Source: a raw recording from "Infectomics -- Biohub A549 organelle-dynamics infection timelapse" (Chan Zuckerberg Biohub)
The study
The collection films live A549 human lung adenocarcinoma cells carrying fluorescent reporters, in 3D over time, to follow organelle dynamics with and without flavivirus infection. With this marker there are 9 uninfected fields (well A2) and 45 fields given Zika virus at MOI 5 (five other wells).

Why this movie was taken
It is one of the uninfected control fields, with no virus or vehicle added; nobody chose it for what it shows. Left panel: light-sheet fluorescence, green = SEC61B (endoplasmic reticulum), magenta = pAL17 (viral infection reporter). The record does not describe how pAL17 works; from general knowledge, flavivirus sensors of this kind are anchored in the ER and move into the nucleus once cut by the viral protease. Right panel: label-free phase of the same field, one plane. 0.260 µm per pixel. 57 frames, 30 min apart, from 5 h to 33 h after the other wells were infected; 9 frames are empty in the archive and shown black. Fluorescence is a projection that may not span the cells' whole depth, shown at gamma 0.7 with fixed contrast; the brightest parts can saturate. Bleaching, drift and focus are uncorrected. Fields of one well can overlap.

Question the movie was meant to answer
Without virus, how do the cells, their ER marker and the location and brightness of the infection reporter behave over this period?

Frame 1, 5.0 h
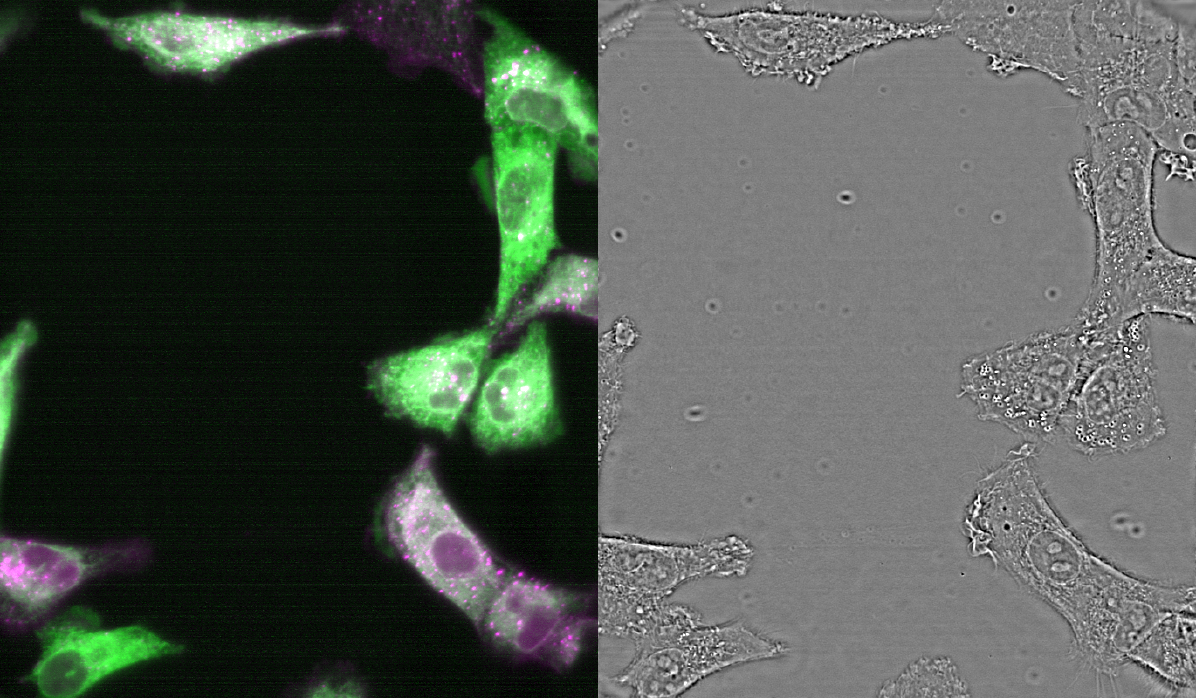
These A549 cells, an epithelial line from lung adenocarcinoma, carry two reporters. SEC61B belongs to the translocon, through which new secretory and membrane proteins enter the endoplasmic reticulum (ER), so it marks ER membrane, including the nuclear envelope. pAL17 reports infection, probably by leaving an ER anchor for the nucleus once viral protease cuts it. Zika virus replicates on remodelled ER, so this uninfected field shows how much both markers change through growth, movement and division alone.

The cells are healthy and sparse: they lie flat on open substrate, with ruffled edges, tapered processes and clear nucleoli in phase. Their ER is densest around the nucleus, thins to a mesh at the periphery and outlines several nuclei. Two neighbouring cells in the central cluster have lobed or divided nuclei, with ER and reporter spots crowded between the lobes.

Expression differs widely between cells, some rich in SEC61B and others in pAL17. The reporter also forms puncta, perhaps lysosomes or aggregates. In the pAL17-rich cells the nucleus already carries reporter signal without virus; this could be uncleaved or leaked protein, or cytoplasmic signal projected over the nucleus. Nuclear signal alone therefore cannot indicate infection; a rise over each cell's own baseline would be more informative.

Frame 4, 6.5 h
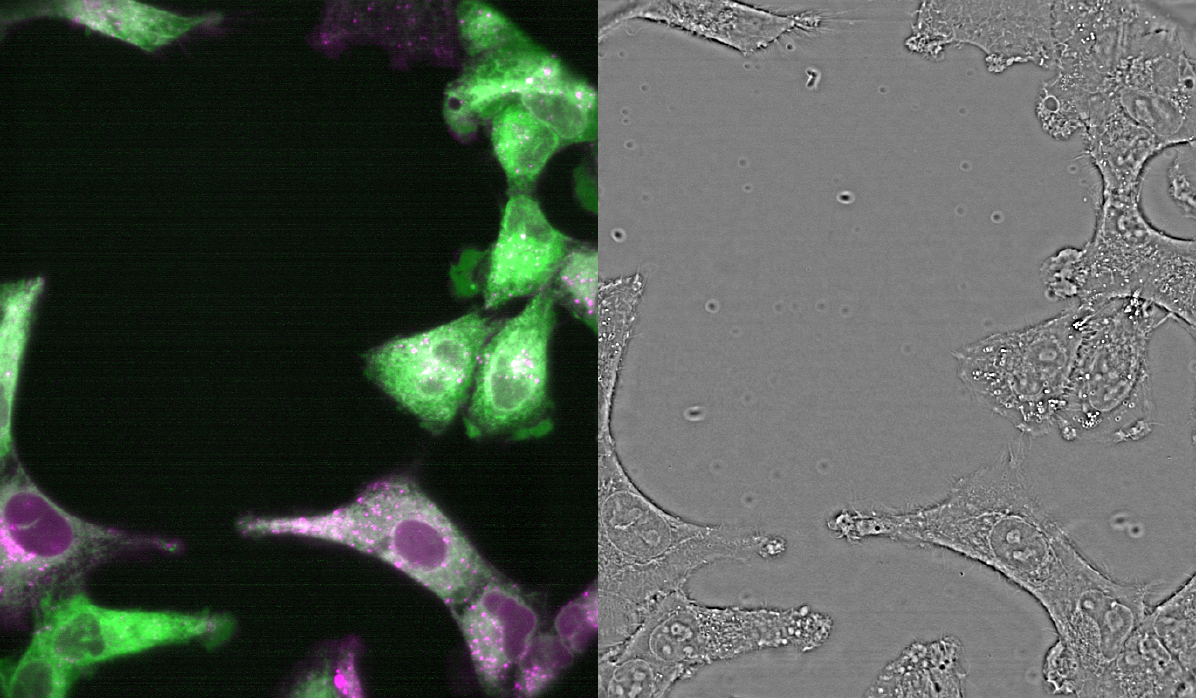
The SEC61B-rich cell in the column of cells has divided. Its oval nucleus was clear at 5.0 h. By 5.5 h the nuclear outline was gone and the ER was streaked, which suggests that the nuclear envelope had broken down and merged into the ER. At 6.0 h two blunt daughters faced each other. By 6.5 h both are spreading, with ER-outlined nuclei and a narrow neck, probably the remaining intercellular bridge. The mother stayed elongated in these samples, though brief rounding could fall between them. Both daughters inherited ER and reporter puncta, and neither nucleus shows a marked gain in pAL17. At the lower-right corner a pAL17-bearing cell probably divided too: it was rounded at 5.5 h, and two cells with small, lobed nuclei lay there by 6.0 h.

The large pAL17-rich cell repolarised, drawing down its old upper tip and growing a long process filled with ER and puncta. Its nuclear and cytoplasmic reporter both slipped by roughly a tenth, so repolarising drove none into the nucleus.

The right-hand cell of the central pair now shows a single indented nucleus, so its lobes at 5.0 h were probably folds or overlying ER.

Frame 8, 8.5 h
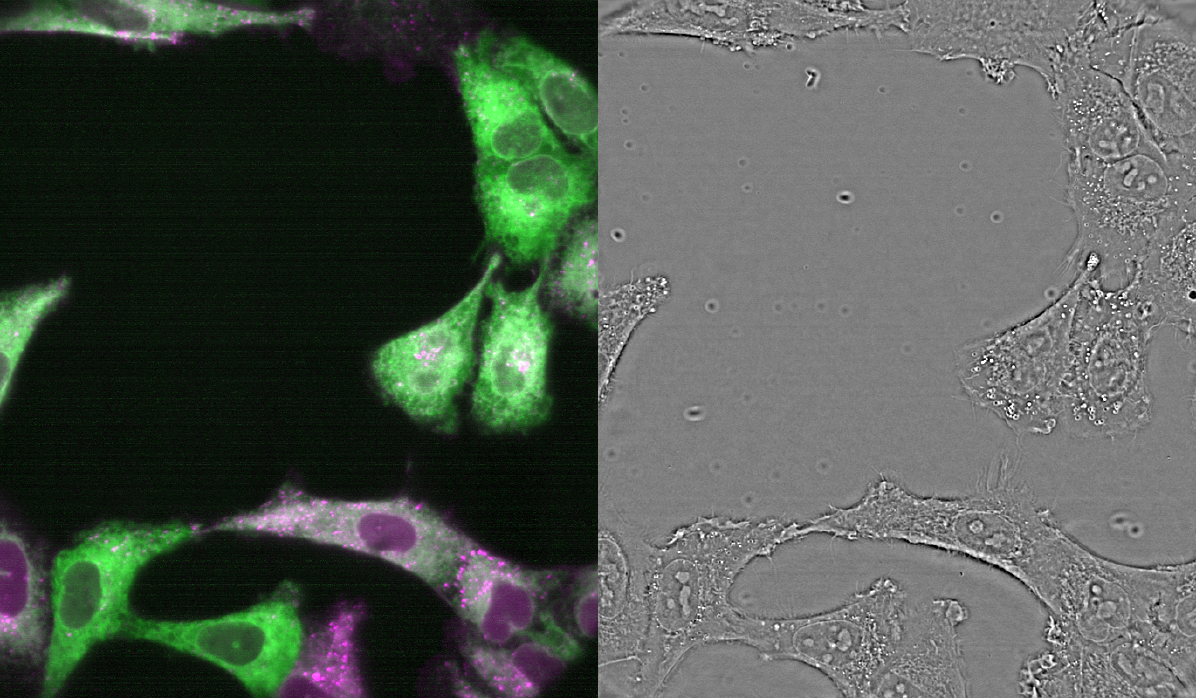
The cells are using the open substrate to move, and the mitotic daughters are completing their return to interphase. The daughters have spread broadly against each other, replacing the narrow neck, and their nuclei have enlarged within smooth SEC61B rims. That fits envelope resealing followed by nuclear import and chromatin decondensation; whether the bridge has been cut is hidden by the overlap.

At lower left, the pAL17-rich cell withdrew its process and moved toward the field edge while a SEC61B-rich cell advanced into the space, perhaps through contact-guided repulsion. That cell then extended an arm, which met the large pAL17-rich cell's process by 8.5 h. Its SEC61B-rich neighbour narrowed, nucleus included, then widened as it spread, showing how cell tension can reshape the nucleus. The bright ER marks inside some nuclei are probably envelope folds.

Nuclear pAL17 shows no clear gain in the SEC61B-rich cells and stays high in the pAL17-rich ones, so movement and contact alone do not visibly shift the reporter.

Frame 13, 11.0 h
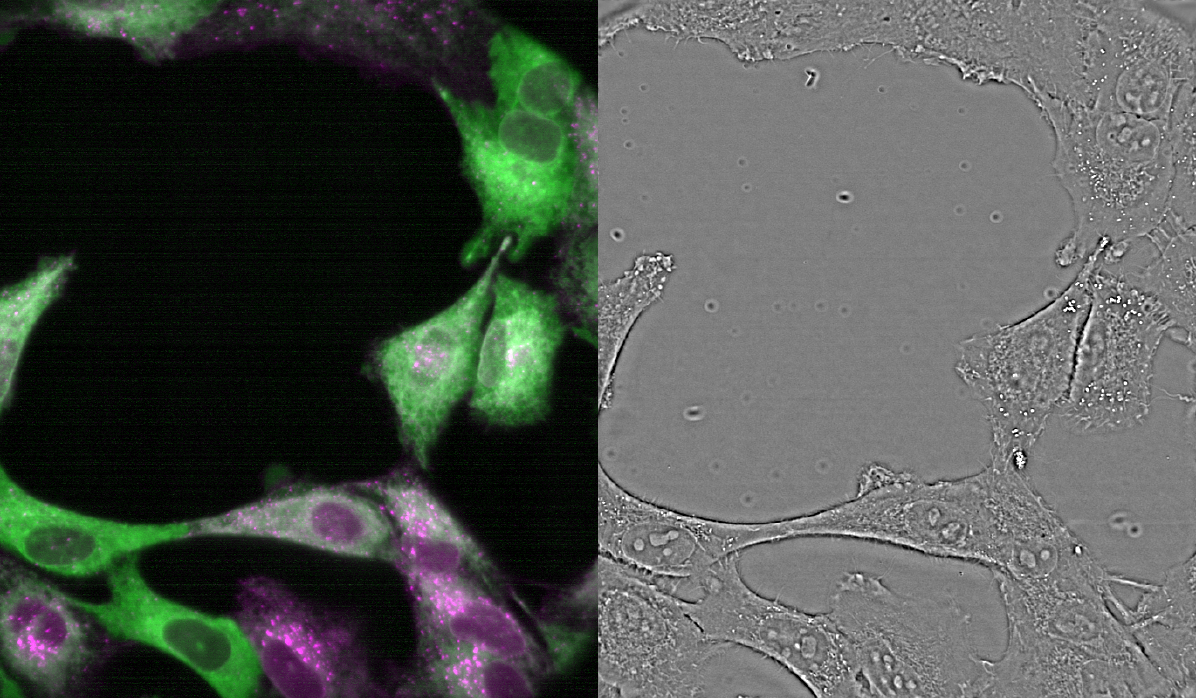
The cells are now forming contacts that last for hours and reorienting along them. At lower left, the SEC61B-rich cell kept its contact with the large pAL17-rich cell and stretched along that axis; its upright nucleus had turned sideways by 10.0 h. The nucleus probably turned through its actin and microtubule links as tension shifted. Smooth, concave free edges on both cells suggest that actomyosin is pulling between anchored ends.

The left cell of the central pair extended a tapered process by 9.5 h, and this converges with one from a pAL17-rich cell below. Above, cells flattened into a broad lamella over the substrate, while the mitotic daughters shifted upward together, still side by side.

The pAL17-rich cell that had retreated to the field edge appears to have moved back beneath the SEC61B-rich cell, which weakens my repulsion idea. Its puncta now crowd beside the nucleus, as lysosomes might. No nucleus clearly gains pAL17. The large cell's nuclear reporter is about a quarter below its 5.0 h level and its cytoplasm about a third below, a joint loss that fits bleaching or dilution better than movement between compartments.

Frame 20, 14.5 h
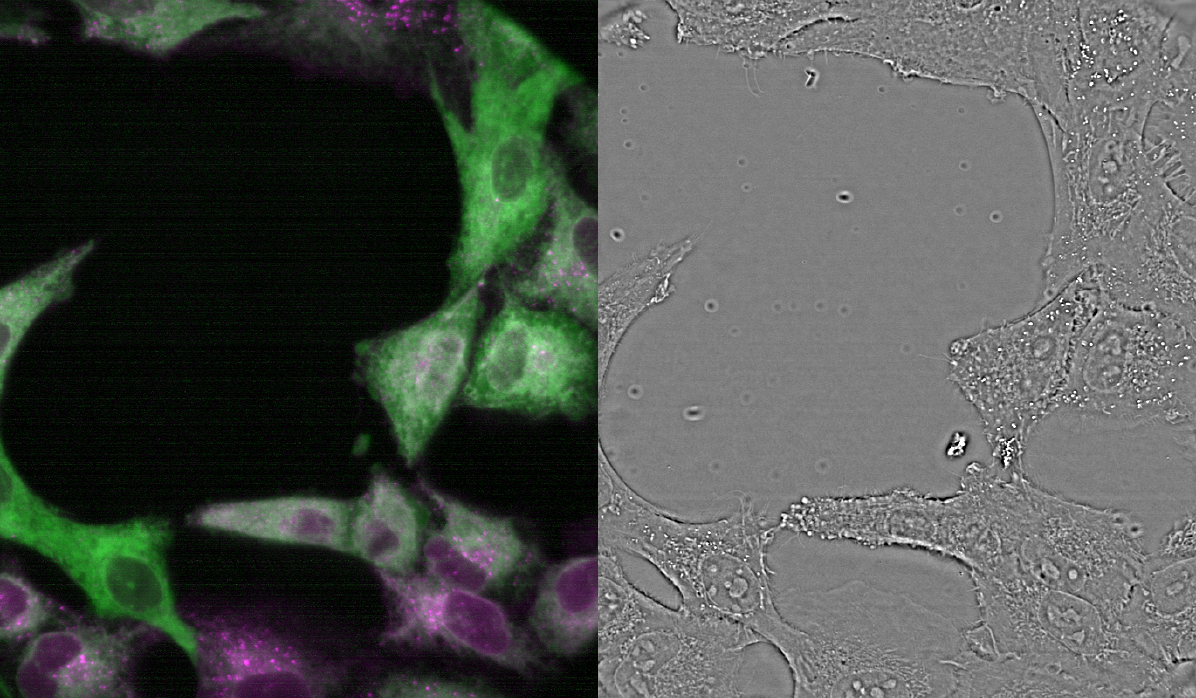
Two pAL17-rich cells have divided. The large one was drawn out, with one nucleus, at 12.0 h. By 12.5 h it had pulled in its process and contracted to a lens about 28 µm long, leaving retraction fibres, with a narrow ER-free band across its centre, probably the chromosomes at metaphase. It had split by 13.0 h, and one daughter had already pushed a tapered process about 18 µm back over the vacated ground. The elongated daughter therefore rebuilt that shape, probably along the fibres; in other cells, daughters respread along retraction fibres into the mother's footprint (PMC7614879). The contact with the SEC61B-rich cell was lost as the mother contracted.

The lower-left cell was round at 11.5 h, ringed by retraction fibres and crossed by an ER-free band. By 12.0 h one daughter lay below and the other at the field edge, reappearing by 14.0 h. The first daughter's two apparent nuclei from 12.5 h are probably lobes of one reforming nucleus.

Daughter nuclei carry pAL17 soon after division, no brighter than the large mother's was at 5.0 h. Reporter probably re-enters or is trapped as envelopes reform, a virus-free source of nuclear signal. The earlier SEC61B-rich daughters have separated.

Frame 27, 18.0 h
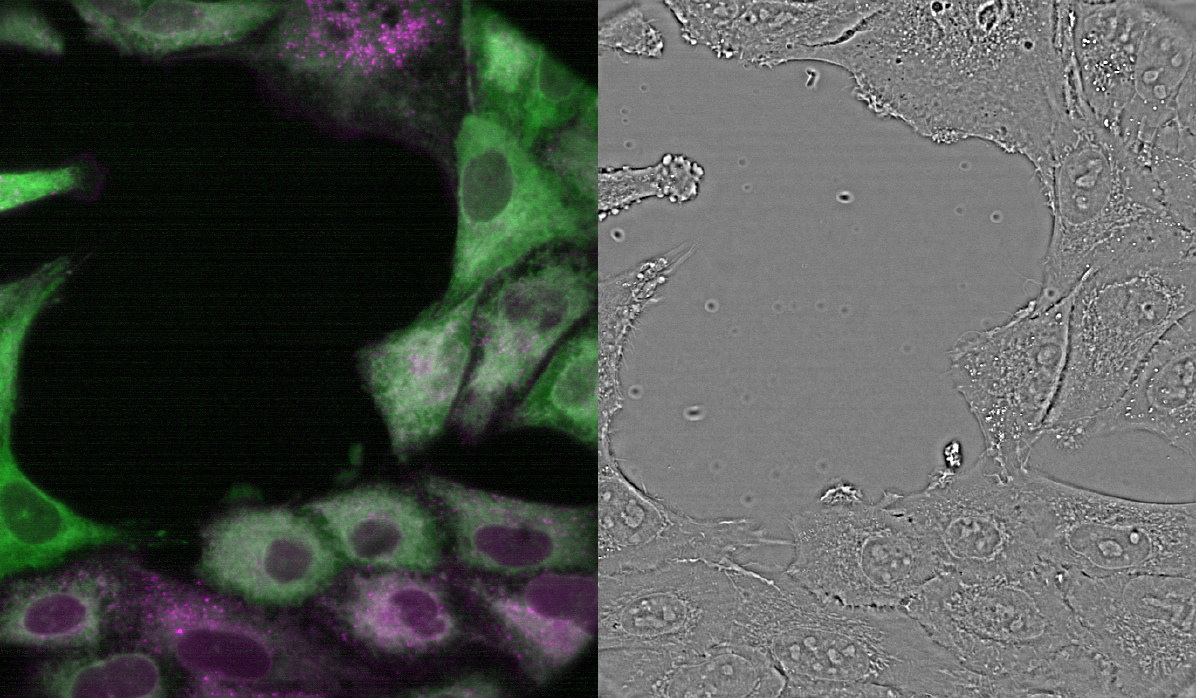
The two daughters of the large pAL17-rich cell are finishing their return to interphase by trading a stretched shape for a spread one. The tapered daughter kept its long process until 15.0 h and had lost it by 15.5 h, probably as tip adhesions failed and actomyosin pulled it in. It then spread beside its sister. Over the same half hour, the puncta-rich cell below filled the gap beneath them. At lower left, the other recent daughter's two nuclear lobes merged into one smooth outline by 17.5 h, as expected if a folded envelope flattens while the nucleus grows.

The central pair has exchanged neighbours. Its right-hand cell moved away, holding on by a tapering arm at 16.0–17.0 h that let go by 17.5 h, while a dimmer, puncta-bearing cell pushed in between. The lower-left SEC61B-rich cell also backed toward the field edge, leaving fine strands, probably retraction fibres still stuck to the substrate.

Above, the puncta-rich cell advanced a broad, ruffled lamella into open space, and a SEC61B-rich process with a blebbed tip entered from the field edge. The two sister nuclei became rounder and lost roughly a third of their pAL17 signal as they flattened, while other pAL17-rich nuclei held steady or dimmed, so this rearrangement brings no nuclear gain.

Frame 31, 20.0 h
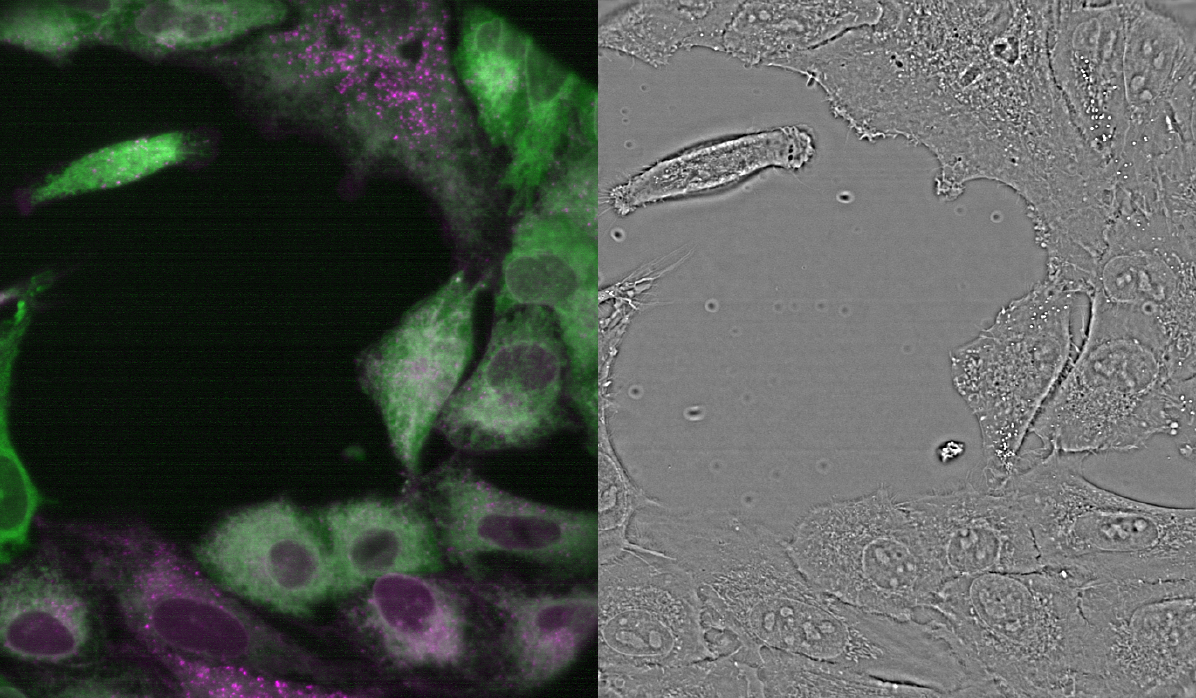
The cells at the gap's right side are exchanging places. The SEC61B-rich cell that bordered the open substrate was drawn back into the group by 20.0 h, its nucleus moving and turning sideways, while the puncta-rich cell advanced along the vacated edge. That cell's pAL17 puncta spread toward the advancing side, perhaps as lysosomes carried along with the cytoplasm. Below, the dimmer cell spread a broad lower end and its nucleus went from tilted to upright to sideways, as shifting tension would produce.

The cell entering from the left is now fully in view, compact and apparently separate from its neighbours. It crept forward while blebbing until 19.5 h, then its tip advanced about 15 µm in half an hour as the blebs gave way to a ruffled front. It probably switched from pressure-driven blebs to actin-driven protrusion.

The lower-left SEC61B-rich cell's rightward arm let go after 18.5 h, and a pAL17-rich cell spread into its space. Nuclear pAL17 shows no clear gain over baseline.

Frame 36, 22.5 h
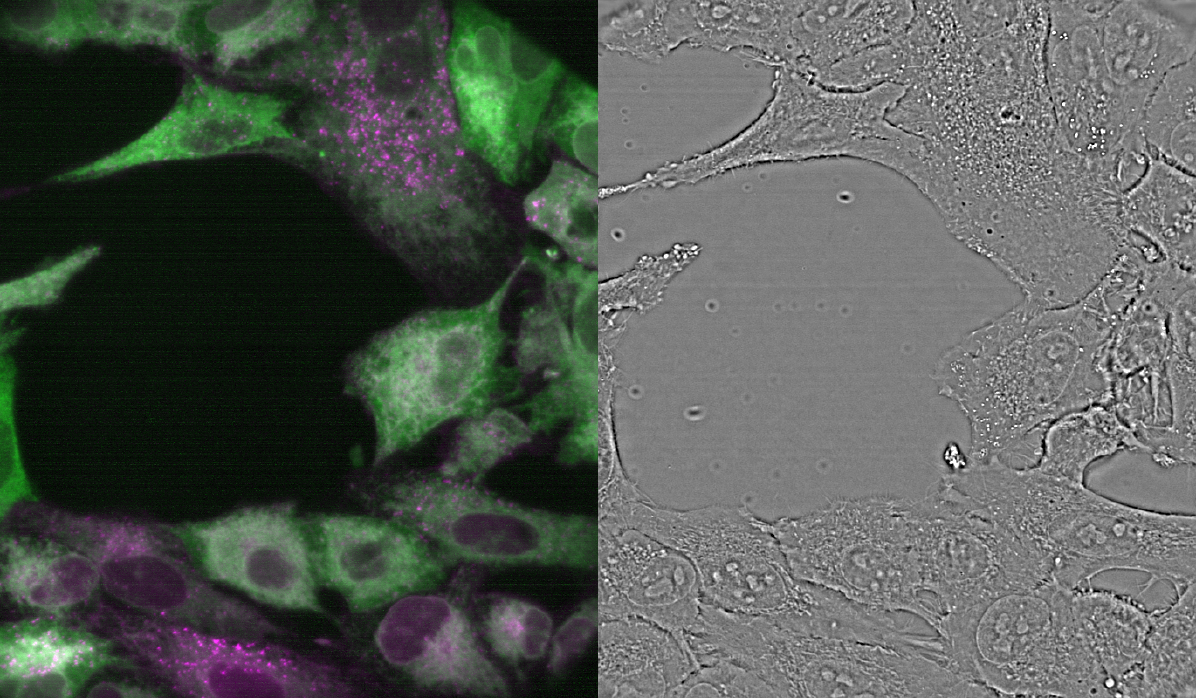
The cell that entered from the left has traded solitary crawling for attachment to the upper group. Its body moved about 27 µm in the half hour to 20.5 h, leaving a long, thin tail, then stayed docked and flattened. Ruffles along the neighbouring puncta-rich lamella gave way to a smooth, concave edge, as expected if protrusion slows and actomyosin pulls between adhesions. Its lower margin now meets the SEC61B-rich cell at the gap's right side.

At lower right, a pAL17-bearing cell divided. It was spread at 21.5 h, round with retraction fibres and an ER-free centre at 22.0 h, and two small cells lie there at 22.5 h. It rounded strongly, as the lower-left mother did at 11.5 h, and kept less of its spread shape than the column cell at 5.5 h.

The dimmer cell beside the gap probably divided too: it lost its nuclear outline and narrowed at 22.0 h, and two compact bodies now occupy its place, the lower one with a small rimmed nucleus. Contraction bringing separate cells into view is less likely, though neighbours also drew back. Established interphase nuclei show no sustained pAL17 gain.

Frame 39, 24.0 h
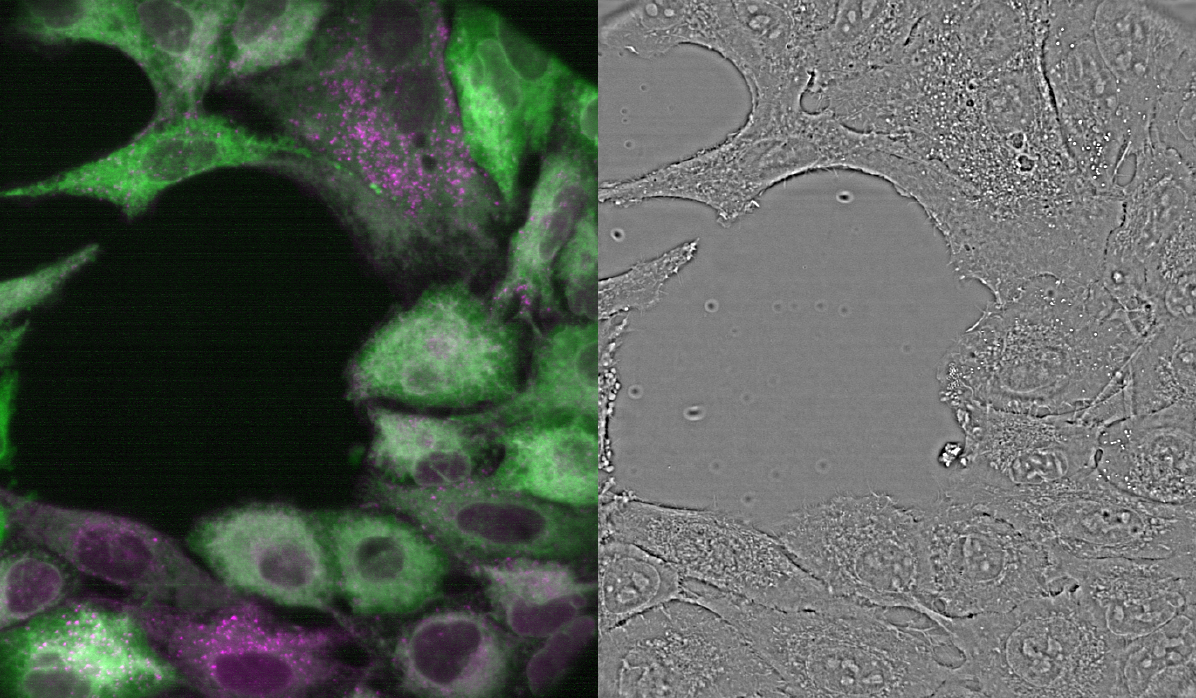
The candidate daughters beside the gap are re-spreading, which strengthens the case that the dimmer cell divided. The two compact bodies both show SEC61B-rimmed, indented nuclei by 23.0 h, as expected if envelopes had just reformed. The lower one then spreads toward the gap, and the bright line across its nucleus is probably an envelope fold. At lower right, the recent daughters have also flattened and their nuclei look larger. Neither nuclear group shows a marked pAL17 gain.

The SEC61B-rich cell above retracted its pointed corners and became compact. ER now obscures its nucleus, but phase still outlines it, so this is not evidence of mitosis. SEC61B-rich cytoplasm also closed the small opening to its right.

The docked cell sent an arm along its puncta-rich neighbour and met a process from above by 23.5 h. Its underside pushed out a ruffled, ER-poor bulge that collapsed by 24.0 h, perhaps because new adhesions failed to hold.

